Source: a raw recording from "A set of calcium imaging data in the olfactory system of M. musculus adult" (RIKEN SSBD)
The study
The authors use in vivo two-photon GCaMP imaging in adult mice to follow sensory neurons, their axon terminals in olfactory bulb glomeruli, and mitral/tufted cells, comparing activity during nasal airflow and during odors at several dilutions.

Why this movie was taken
It is one of many odor trials, a narrow strip scanned at about 28 Hz to follow single sniff cycles. The mouse is tracheotomized, with artificial sniffing, one cycle per 0.6 s (inferred). GCaMP3 reports calcium in mitral/tufted cells (dendrites in glomeruli, inferred). Odor: valeraldehyde 1:100 (inferred from label) for 12 s; onset about 55 s is inferred, not recorded. Both panels show the same 294 x 24 µm strip: top, fluorescence (gray); bottom, dF/F against the 48-53 s mean (black no change, red +30%, yellow +80%, white +150% or more, blue -25%, cyan -50%). Frames are 0.092 s apart, each the mean of 3 scans, covering 48.0-75.9 s of an 81 s recording. The dF/F is blurred by 4 µm, with detector offset not subtracted; motion and bleaching are uncorrected. There is no breathing trace.

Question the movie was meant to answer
Does mitral/tufted cell calcium change over sniff cycles and around the odor exposure, and if so when and where in the strip?

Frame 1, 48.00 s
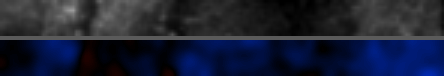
Mitral and tufted cells are the output neurons of the olfactory bulb. Each typically sends one apical dendrite into a single glomerulus, where its tuft receives glutamate from the axons of sensory neurons that share one odorant receptor, while local periglomerular and short-axon cells shape that input. Calcium enters the tuft through synaptic receptors and voltage-gated channels. GCaMP3 smooths this signal, but its reported decay constant is about 150 ms and sniff-locked ripples have been seen with it in mitral/tufted tufts [PMC4429559], so a 0.6 s sniff should be visible, though blunted. In other work, airflow alone can drive this rhythm, partly because sensory neurons respond to mechanical pressure [PMC7378796]. The trial asks how valeraldehyde, an aldehyde that excites only some receptor types, changes that activity.

Here the odor has probably not arrived, and the cells are at rest or following airflow. Textured fluorescent patches, probably dendritic tufts in neighboring glomeruli, are separated by dim gaps that may be vessels or unlabeled cells. Calcium signal sits modestly below the baseline mean over much of the strip, most evenly in the patch at the far end from the brightest spot (about 12% below), and near the mean in the brighter tuft region shown close up. This could be a trough between sniffs, but one frame cannot separate that from slow drift or tissue movement; the slight positive spots along the dim gaps are probably noise or motion.

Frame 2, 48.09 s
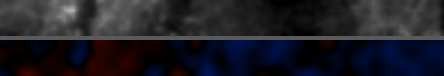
Calcium in the mitral and tufted tufts may be starting to climb out of a trough between sniffs. Within about 0.09 s, the broad tuft region beside the brightest spot goes from near the baseline mean to slightly above it, and the patch at the far end recovers most of the way to the mean while staying a little below. If airflow is responsible, sensory axons would be releasing a fresh pulse of glutamate onto the tufts, with some glomeruli ahead of others or driven more strongly.

The speed argues against bleaching or slow drift as the cause of this step, but not against movement. A small below-mean spot now sits at the edge between the brightest spot and the neighboring dim gap, where the signal was above the mean just before, as expected if tissue shifts slightly. Two frames cannot establish a rhythm; a return near 0.6 s would support sniff-driven activity, though airflow-locked tissue movement could share that period.

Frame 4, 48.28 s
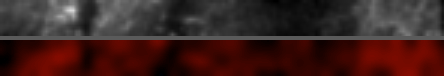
The mitral and tufted tufts appear to be loading calcium together, as expected if a pulse of airflow made sensory axons release glutamate in many glomeruli at once. Within about 0.2 s, signal goes from near or below the baseline mean to above it along almost the whole strip, by roughly 5-15%. Most of the rise comes in the first 0.09 s and then slows. The far-end patch, below the mean at the start, is now among the strongest at about 14%, along with the tuft region around the brightest spot at about 13%. The dimmer middle lags slightly and rises less, perhaps through weaker input or because uncorrected detector offset mutes its dF/F.

This supports the climb suggested earlier. The dendritic texture stays in place, which argues against large sideways movement, and the dim gap by the brightest spot rises only about 5%. A small shift in focus could still contribute. Activity this widespread need not involve odor, and the sniff rhythm remains untested until the signal falls and returns.

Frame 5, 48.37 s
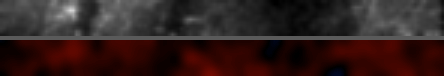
Calcium in the mitral and tufted tufts seems to have stopped rising together and is starting to fall, unevenly. The far-end patch, among the strongest 0.09 s ago, loses roughly half of its rise, from about 14 to 7% above the mean. The tufts around the brightest spot stay above the mean but also fall, from about 13 to 8%, while the middle nearest them barely changes. If airflow drove the rise, the pulse of glutamate is probably ending and the cells are pumping calcium out, with timing or strength that differs between glomeruli.

The fall is quick but not beyond GCaMP3, whose reported decay constant is about 150 ms [PMC4429559]; a small focus shift or noise may still contribute. The local rise in the middle and the below-mean spots in the dim tissue are too brief and small to interpret. One falling step does not yet make a sniff cycle.

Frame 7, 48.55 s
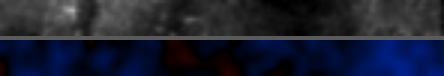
The mitral and tufted tufts have now shed the calcium signal they gained, and the activity is back in a trough much like the one at the start, about 0.55 s earlier. That return is the first support here for a cycle near the 0.6 s sniff, though one cycle is not yet a rhythm.

The far-end patch and the tufts around the brightest spot drop near or below the baseline mean within 0.09 s. The dim middle stays slightly above for that step, then mostly follows, leaving only small positive spots. Since the middle also lagged on the rise, its glomeruli may receive airflow-driven input later, though the signal there is noisy. The far-end patch ends lowest, roughly 10-12% under the mean.

Ending glutamate release and calcium pumping could explain the fall, which is fast but compatible with a GCaMP3 decay constant near 150 ms in other work [PMC4429559]. Dendritic landmarks stay in place, so sideways movement is unlikely; an airflow-locked focus shift is an alternative that one cycle cannot exclude.

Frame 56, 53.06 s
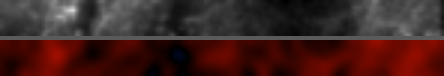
The mitral and tufted tufts are still cycling in a resting rhythm, with no sign yet of an odor response. The earlier frame caught a trough and this one a crest, so the difference is mostly phase. In the cycle ending here, calcium signal falls from a crest to a trough within about 0.3 s, then climbs to the next crest about 0.55 s after the last. Across the cycles so far the period averages 0.60 s, the expected sniff, which strengthens the case for airflow-driven glutamate release. This crest reaches roughly 15% above the mean in the far-end patch and around the brightest spot, a little more than the previous crest, within what single sniffs could vary.

The middle tissue does not lag in this cycle, so the earlier suggestion of later input there looks doubtful. The rise and fall take nearly equal times, as expected when each pulse of input is itself as slow as the sniff and GCaMP3 follows it with some smoothing. The dendrites neither move sideways with the rhythm by more than about 0.1 µm nor look sharper at crests than at troughs in the far-end patch, so focus shift is an unlikely main cause, though a small contribution cannot be excluded.

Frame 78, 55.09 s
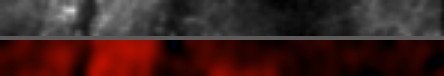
One patch of mitral and tufted dendrites now seems to be answering the odor, breaking from the rhythm it shared with its neighbors. Through the latest cycle, calcium signal rises across the strip from a trough to a crest, then falls toward the mean. The next trough is due about now, but the tuft patch across the dim gap from the brightest spot instead jumps within about 0.09 s from about 6% to roughly 20% above the mean. The far-end patch, which swings most between sniffs, stays near the mean.

The responding area is about 45 µm wide and ends at dim gaps, as expected for part or all of one glomerulus whose sensory axons carry a valeraldehyde-sensitive receptor. A focus shift explains such a local, out-of-phase rise poorly. The brightest-spot tuft and the middle tissue also rise slightly, to about 12 and 8%, perhaps from weaker input. The timing fits the inferred odor onset, but one step must persist or repeat to be convincing.

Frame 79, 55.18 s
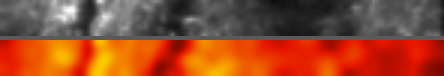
The mitral and tufted cells are now responding strongly along most of the strip, so valeraldehyde has probably reached the sensory neurons. Within about 0.09 s, calcium signal in the patch that rose first climbs from about 20% to roughly 55% above the mean, up to 70% at its edge by the dim gap. The brightest-spot tuft and the near part of the middle, barely raised before, jump to about 50-55%, and the farther middle to about 35%, well beyond any resting crest described so far. The early step was therefore the leading edge of a wider response, not one confined to a single patch.

A strong odor dose recruits many receptor types in other work, and the best-driven glomeruli often fire first, which could explain this order. The far-end patch, the strongest swinger at rest, now rises less, to about 25-30%, perhaps because its receptor is less sensitive to this aldehyde. That reversal, at a time when a trough was due, argues against a focus shift as the main cause. The dim tissue by the brightest spot also reaches about 35%, possibly from thin dendrites or out-of-focus light from active neighbors.

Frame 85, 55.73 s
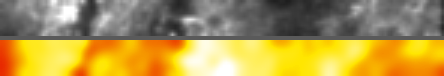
Valeraldehyde is now driving a strong, sustained calcium load in the mitral and tufted cells, and the glomeruli differ in strength and in how soon they saturate. Most of the rise comes within about 0.2-0.3 s. The brightest-spot tuft then levels off near 100-108% above the mean, and the middle tissue nearest the early patch reaches about 120-135%, with spots near 150%, while its darker part stays near 90%. The far-end patch rises about as quickly as the middle but to a lower plateau, roughly 65-70%, perhaps because its receptors are less sensitive.

The patch that led the response is already full at about 65% by 55.3 s and gains no more, dipping a few percent and returning, while its neighbors keep loading. So my suggestion that the earliest glomerulus was the best driven looks wrong, unless its sensory neurons or their synapses saturate early. Periglomerular inhibition could also cap it; the movie cannot separate these. The tissue shifts by less than about 1 µm, so movement is an unlikely cause. A shallow dip of about 10 percentage points in the brightest-spot tuft at the end of this interval may be the first sniff trough riding on the plateau.

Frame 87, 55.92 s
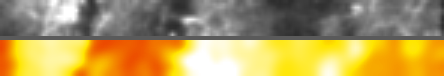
The glomeruli are splitting further under the odor: the patch of mitral and tufted dendrites that responded first is losing calcium while its neighbors hold or still gain. The early patch barely changes over the first 0.09 s, then drops throughout, from about 65% to roughly 45-65%, about 52% on average. In the same time the brightest-spot tuft climbs to about 115%, and the most active middle tissue reaches about 150%, probably the crest of the next odor sniff. The far-end patch holds near 60-80%, still on its plateau.

This decline suggests a response that peaks early and fades. Release from the sensory axons may be falling, or periglomerular cells, driven partly by strongly active neighbors, may be inhibiting tuft and axon terminals. An earlier sniff trough confined to this glomerulus is also possible, and whether it recovers within the next cycle would help tell. The change stops at the dim gaps and landmarks stay put, so movement is an unlikely cause.

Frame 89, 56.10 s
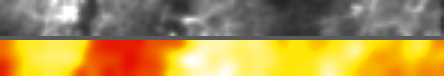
The mitral and tufted dendrites in the patch that responded first keep losing calcium despite ongoing odor drive nearby, and now their strongest neighbors have begun to fall too. In two similar steps over about 0.2 s, the early patch drops from about 52% to 37% above the mean, a little over half its peak. A bent bright dendrite inside it dims without moving, so the loss is probably real calcium clearance as input weakens.

The most active middle tissue eases from about 150% to about 110-140%, and the brightest-spot tuft slips to around 100%. The far-end patch holds near 60-85%, the last to turn down. The shared decline could be the falling phase of a sniff riding on the odor plateau, with fading or inhibition added in the early patch. Sensory adaptation and periglomerular inhibition both remain possible; a rebound within the next few tenths of a second would favor the sniff.

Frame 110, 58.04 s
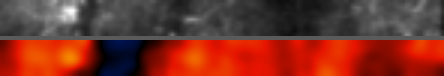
Under continued odor, most mitral and tufted tufts settle from the first surge into a smaller, sniff-paced response, while the patch that answered first falls nearly silent. The neighbors rebound on the next sniff, the brightest-spot tuft from about 70 to 93% by 56.5 s, but the early patch gives only a brief shoulder and keeps falling. In the latest cycle, calcium in the brightest-spot tuft climbs from about 40% to 75% above the mean within 0.3 s, then falls back, close to the 0.6 s sniff. The middle swings similarly and the far-end patch less, and their troughs stay above baseline, so odor drive persists.

The early patch's core instead sits between the mean and about 4% below it through this cycle, with almost no crest. That rules against a passing sniff trough as the reason for its decline. Most of its airflow-driven swing has gone too, which could alone put it below a baseline that includes resting crests. Inhibition that grows with activity elsewhere can do this to sensitive glomeruli [PMC11908152]; so could sensory neurons held too depolarized to spike, as their sodium channels inactivate [PMC8092659]. The core's flatness beside swinging neighbors also weakens focus shift as the main cause of the rhythm.

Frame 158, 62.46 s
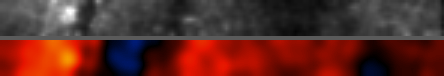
The mitral and tufted cells are adapting to the continuing odor, though each glomerulus does so to a different degree. The brightest-spot tuft still follows each sniff strongly, from about 17% above the mean at its trough to roughly 45-50% at its crest. Since 58 s its crests have sunk from about 75% and its troughs from about 40%, so the whole level has dropped while the swing itself, 30-35 percentage points, has hardly changed: the sustained calcium load fades more than the sniff-paced drive. The middle nearest the early patch now crests at only about 28%, down from about 60%, with a smaller swing, and the far-end patch swings around baseline much as at rest.

Sensory adaptation, growing inhibition or a weakening odor supply could each lower the response, but a falling supply alone would have to affect glomeruli with different sensitivities unequally. The early patch's core stays suppressed, roughly 5-10% below the mean, with a ripple about half its resting size. A small inner part of the far-end patch now joins it near or below the mean, perhaps locally inhibited; slow bleaching or focus drift could deepen these modest negatives.

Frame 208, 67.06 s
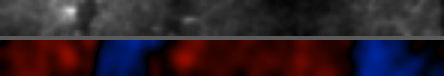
Late in the odor, the mitral and tufted tufts still follow each sniff, but the far-end patch is slipping into suppression. This frame is a trough, so its low signal is not the odor response ending. In the latest cycle, about 0.6 s long, the brightest-spot tuft still crests at about 40% above the mean, somewhat below 62 s, and the near middle at about 27%, unchanged since then. Adaptation has leveled off in the middle and slowed in the brightest-spot tuft.

The far-end patch, strongest in its inner part, now sinks to about 10-17% below the mean and recovers only to between the mean and 5% above, whereas its resting crests reached about 13-15% above. Its inner part, the small suppressed spot at 62 s, barely reaches the mean even at crests. Inhibition recruited by active neighbors could do this, as could fading sensory input. Even bleaching fits poorly, since the middle's crests hold, but local focus drift remains possible. The early patch's core also stays suppressed, about 4-11% below the mean, with a ripple about half its resting size. Odor should end near 67 s, so recovery in these patches would be telling.

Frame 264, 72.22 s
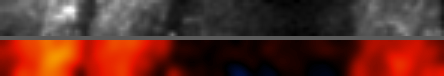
The mitral and tufted cells pass into the post-odor phase, and the pattern across glomeruli partly reverses. Just after the expected odor end, the whole strip loses drive together: the sniff at 67.2-67.4 s leaves only a weak crest, and by 67.7 s calcium falls to about 4% below the mean in the brightest-spot tuft and 15-20% below in the early patch's core and the far end. A clean-air sniff or a brief airflow disturbance as the odor switches off could do this. From 67.9 s the brightest-spot tuft follows each sniff again, cresting at 40-48%, far above rest, as if some odor or excitability remained. The far-end patch escapes suppression with it, its outer part cresting near 25%.

The patch that answered first and then fell silent recovers later and in steps. Its core stays below the mean until about 69.5 s, then crests higher over successive sniffs, swinging from about 6% to 36% above the mean in the cycle just completed. The middle loses its odor drive by about 67.5 s, undershoots to about 10% below, then returns to roughly its resting ripple.

This recovery after odor favors reversible silencing over bleaching. Sensitive sensory neurons in the early patch may be leaving depolarization block and responding to residual odor; release from inhibition could also act in both patches. Slow sideways drift of about 1 µm cannot explain a sniff-paced recovery in separate patches.

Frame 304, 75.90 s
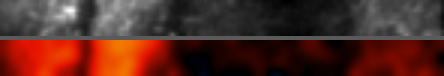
The early-responding patch is still gaining strength after the expected odor end, while the other mitral and tufted tufts settle toward rest. Its core's calcium now swings from about 18% above the mean at the trough to 54% at the crest just passed, making it the strongest responder in the strip. The brightest-spot tuft's crests weaken to about 40%.

The far-end patch loses its rebound, swinging from about 11% below the mean to 14% above, much as at rest, and the middle ripples within about 5% of the mean, also as at rest. A single release from inhibition, suggested earlier for both patches, therefore looks less likely. The early patch may hold a highly sensitive receptor: as residual valeraldehyde washes out, its sensory axons could leave depolarization block and fire again while less sensitive glomeruli fall quiet. Slow local disinhibition remains possible.

Tufts climb from trough to crest in about 0.2-0.3 s together, so the sniff rhythm persists. In the early patch its swing was about 10 percentage points at rest and 6 in odor, and is 36 now, in tissue that has barely moved, which a focus shift alone would not produce.

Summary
Mitral and tufted dendrites collect odor-driven input from sensory axons in glomeruli, and GCaMP3 reports the resulting calcium load. Before odor (48.0 to about 55 s), tufts brighten and dim together every 0.60 s, the expected sniff, with crests of about 5-15% above the mean. Between 55.09 and 55.18 s, valeraldehyde probably reaches the sensory neurons. One patch beside the brightest-spot tuft leads and is full at about 65% by 55.3 s; its neighbors climb until 55.9 s, the middle to about 135% and the brightest-spot tuft to 115%. The leading patch fades from 55.9 s and its core is at or just below baseline by 57.5 s and 5-10% below later, while its neighbors settle into sniff-paced responses that partly adapt. The far-end patch slips into suppression by 67 s. Near 67.2-67.7 s the whole strip loses drive. From 67.9 s the brightest-spot tuft and the far end follow sniffs again, the middle undershoots for about 2 s, and from about 69.5 s the leading patch recovers until it is the strongest at 75.8 s.

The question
The movie answers clearly that calcium changes both over sniffs and around the odor. The odor response starts at 55.09-55.18 s, peaks near 55.9 s and ends in the middle near 67.2 s, about 12 s later as expected; the brightest-spot tuft stays driven at 40-48% crests afterward. The fractional response is largest in the dim middle, the rise in fluorescence itself largest in the brightest-spot tuft. It is weaker at the far end, and brief then reversed in the leading patch. The 0.60 s cycle appears before, during and after odor. Without a breathing trace it cannot be tied to airflow directly, but dendrites at rest do not move sideways with it by more than about 0.1 µm, and in the leading patch its size goes from about 10 percentage points at rest to 6 in odor and 36 after, which a focus shift would not produce. Three sister trials repeat the onset, the early peak and fade of the leading patch, and the drop near 67.5 s. Two of them also repeat its suppression below baseline and later rebound; in the third, labeled trial 1, it stays near baseline without rebound.

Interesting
First, the leading patch peaks earliest, falls silent during odor, then outgrows its neighbors afterward. Across four trials the rebound is larger at 71.5-73 s (crests of about 46, 36, 21 and -1%) when the far end's outer odor peak was smaller (about 61, 71, 92 and 143%). A sensitive receptor whose sensory neurons are held too depolarized to spike would recover sooner after a weaker stimulus [PMC8092659 for sodium-channel inactivation]; inhibition that scales with activity elsewhere and falls hardest on sensitive glomeruli would too [PMC11908152]. In other work mitral/tufted suppression largely survives block of presynaptic inhibition [PMC8578712], so inhibition of the tufts themselves needs testing. I am confident of the pattern and unsure of the cause. A dilution series with axon-terminal imaging would help: block predicts silent terminals at high dose and sustained firing at low dose.

Second, the middle, the tissue with the largest fractional response, drops about 10% below its baseline mean at 67.6-68.4 s and is back near its resting level and ripple by 70-72 s. Adapted input or brief inhibition could do this. My confidence is moderate; the recovery speaks against bleaching. Local GABA receptor block would test it.

Third, in the brightest-spot tuft, crests sink from about 75 to 50% and troughs from 40 to 17% between 58 and 62 s, so the swing of 30-35 percentage points hardly changes while the level beneath it falls. Sniff-paced drive may adapt less than sustained drive. My confidence is moderate. Varying sniff rate with a recorded airflow trace and a faster indicator would test it.

